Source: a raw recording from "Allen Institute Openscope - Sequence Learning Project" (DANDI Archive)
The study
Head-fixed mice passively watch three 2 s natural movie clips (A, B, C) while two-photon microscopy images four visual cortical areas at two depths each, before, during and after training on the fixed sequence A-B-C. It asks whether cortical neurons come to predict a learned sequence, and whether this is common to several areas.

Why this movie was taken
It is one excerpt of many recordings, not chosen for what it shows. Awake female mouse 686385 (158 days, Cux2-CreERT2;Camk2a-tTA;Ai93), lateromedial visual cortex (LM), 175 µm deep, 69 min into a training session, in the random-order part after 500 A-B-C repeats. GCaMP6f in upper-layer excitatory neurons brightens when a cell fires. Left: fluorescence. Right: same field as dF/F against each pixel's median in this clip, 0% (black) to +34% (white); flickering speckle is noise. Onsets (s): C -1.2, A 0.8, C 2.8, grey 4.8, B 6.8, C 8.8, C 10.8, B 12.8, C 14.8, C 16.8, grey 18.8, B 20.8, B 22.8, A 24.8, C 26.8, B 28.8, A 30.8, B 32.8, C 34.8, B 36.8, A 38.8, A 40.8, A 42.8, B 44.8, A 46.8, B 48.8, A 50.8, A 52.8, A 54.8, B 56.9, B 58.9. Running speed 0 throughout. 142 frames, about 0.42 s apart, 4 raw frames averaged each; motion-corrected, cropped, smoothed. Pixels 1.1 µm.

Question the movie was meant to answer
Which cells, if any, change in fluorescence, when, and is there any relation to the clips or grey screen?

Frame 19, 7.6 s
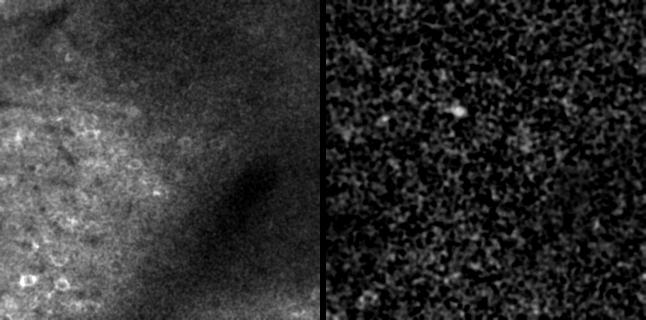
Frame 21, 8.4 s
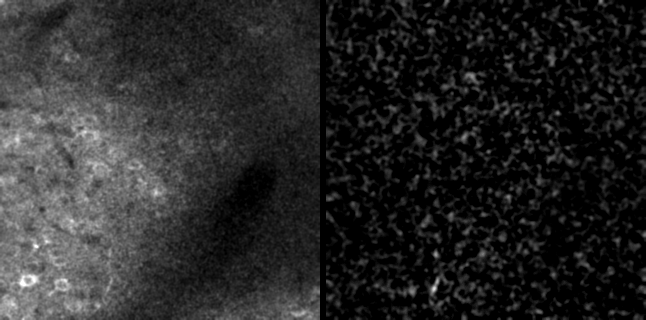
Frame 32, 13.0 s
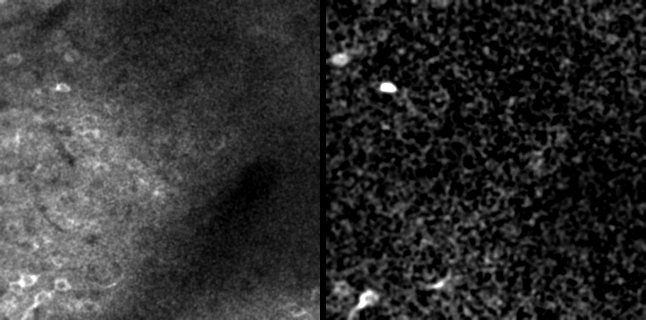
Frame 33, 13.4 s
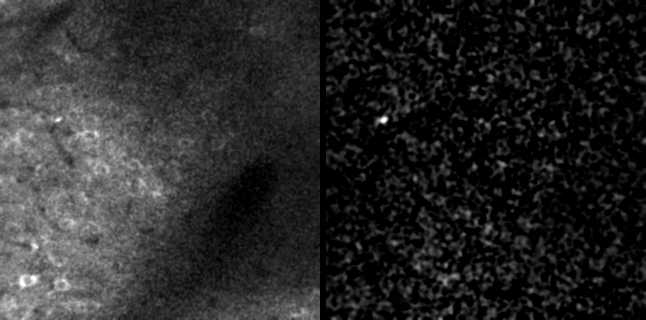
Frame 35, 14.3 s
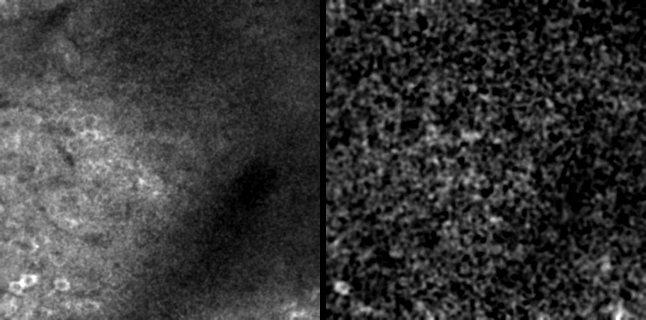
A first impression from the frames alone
C-linked edge neuron: fixed latency with all-or-none failures that may depend on the preceding clip. The cell rises only 0.4 to 0.6 s into C, in four of seven onsets, and in no A, B or grey. Sorted by predecessor, it fires at both A-to-C onsets (2.8, 26.8 s), one of two C-to-C onsets and one of three onsets in the trained B-to-C order. Its precise timing suggests a feature in C, while the failures suggest gating by sequence context, recent C history, gaze or arousal. Adaptation explains part: the smallest burst (53%) came only 2 s after the previous C onset and large ones followed 8 and 10 s gaps, but it failed after 6 s and fired after 4 s. A firing at 35.3 s in a full A-B-C run shows expected order does not abolish it.

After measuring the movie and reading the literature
One neuron reliably marks movie clip C
One nerve cell in a mouse's visual cortex lit up about half a second into one particular movie clip on 23 of 27 showings in three one-minute excerpts spread over ten days, and on none of 63 showings of anything else; its few misses were not shown to depend on which clip came before.

First, what could not be tested: no raw 0.1 s frames, pupil, gaze, clip images or full session were available, so neither the cause of this cell's misses nor its exact latency jitter can be settled.

A faint neuron at the edge of an LM field brightens briefly in movie clip C and at no other time seen. In the excerpt it responds clearly at four of seven C onsets, peaking 0.43 to 0.56 s in with rises of 23 to 46% against 2.5% noise, and in none of 23 A, B or grey trials. The counts do not change with ROI size or threshold. The signal is soma-sized, without gross movement or a brightness change. 'All-or-none' is too strong: one 'failure' has a small cell-shaped response.

The same cell could be found on days 164 and 168 by image registration and its neighbour. It again responded only in C, at the same phase: 10 of 11 and 9 of 9 onsets. In all, 23 of 27 C onsets (19 at the strictest setting) and 0 of 63 others. The strongest C-locked pixel in each whole field lies within 2.2 px of it. Something early in C is therefore by far the best account of when it fires; which feature is untested.

Gating by preceding clip is not supported. On day 168 the cell answered C after A, B, C and grey alike; on day 164 its one clear miss followed A. C after B succeeded in 3 of 5, otherwise 20 of 22 (p = 0.14, low power). Adaptation has no consistent effect. Shared arousal remains possible: a second C cell responded on two trials where this one nearly failed, yet both were weak at 10.8 and 14.8 s. Misses were commoner on day 158 (3/7) than later (1/20; post hoc p = 0.042), and poorer imaging is an unlikely reason because successful responses were equally large. Larger responses after A (p = 0.012) are post hoc, driven by day 164 and absent on day 168.

Processing: averaging four raw frames blurs latency but cannot create clip selectivity; median-based dF/F and the display cap do not matter because I used the left panel; some saturation there is not expected at this faint cell. Excerpting matters for the misses: seven onsets made chance patterns by predecessor likely, and the added sessions removed them.

Nearest known: sparse, precisely timed, gain-variable movie episodes in mouse V1 (PMC8397750). This is one LM cell in one mouse of that kind. No paper from this dataset was found.

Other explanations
1. Gating by preceding clip as the main cause of misses: about 8%. For: in the main excerpt A-C 2/2, B-C 1/3, C-C 1/2. Against: pooled B-C 3/5 against 20/22 otherwise, Fisher p = 0.14 (low power); A-C misses at 48.8 s on day 164; B-C succeeds on days 164 and 168. Context effects limited to day 158 are not excluded.
2. Adaptation to recent C: about 10% as a contributor. Gap against response size: Spearman +0.40 (p 0.37), +0.07 (p 0.85), -0.34 (p 0.42). For: three C in a row on day 168 declined (0.53, 0.41, 0.28), though all were clear.
3. Arousal or gaze: about 25% as a contributor, untested. Against a purely shared signal: the second C cell responded clearly at 8.8 s (day 158) and 48.8 s (day 164), when this cell hardly did; between-cell trial correlations 0.39, 0.12, 0.17, none significant, all positive. In its favour, both cells were weak at 10.8 and 14.8 s on day 158.
4. Day-158 misses caused by poorer imaging or z shift: about 8%. For: the cell was dimmer (813 against 1242 raw units). Against: successful day-158 responses were as large in dF/F as on day 168 and the 5-MAD threshold was 0.12.
5. Chance or a display artefact: under 1%.

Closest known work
PMC8397750 (passages read), nearest: mouse V1 L2/3 cells answer repeated natural movie clips with sparse episodes, about 0.6 s long, stable in time over weeks but variable in gain between trials and weeks. Same: brief fixed-phase episode, stability over days, variable gain. Left as new here: a single LM example with three shuffled clips and grey.
PMC8397766 (passages read): representational drift for movies in V1; not explained by eye movements; pupil size correlates with trial gain (r = 0.31).
PMC10849505 (passages read): V1 sequence learning, ABCD against ABBD/ACBD gratings; tests sequence context over many trials.
PMC12803279 (passages read): adaptation and global context change V1 L2/3 responses. Related only to the gating idea.
PMC2860500 (abstract only): response to an image depends on the preceding image.
PMC10619982 (abstract only): 'movie-fields' in the mouse visuo-hippocampal network.

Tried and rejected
Gross motion or flicker as cause: rejected. Gap since last C: no consistent relation. Predecessor as a rule: contradicted by day 168 and by the day-164 A-C miss. Projection, averaging and excerpting: see full report. First unbiased search used a t score and placed its top site 4-10 px off the cell with fringe duplicates; an amplitude search corrected this. The fixed-order movie of another mouse (constant context) was uninformative: two weak sites, none over threshold; the two other random-order mice had only 4-5 C trials and no strong site. A neighbouring C cell also responds after some C clips end (5.04 and 29.42 s): noted, not pursued.

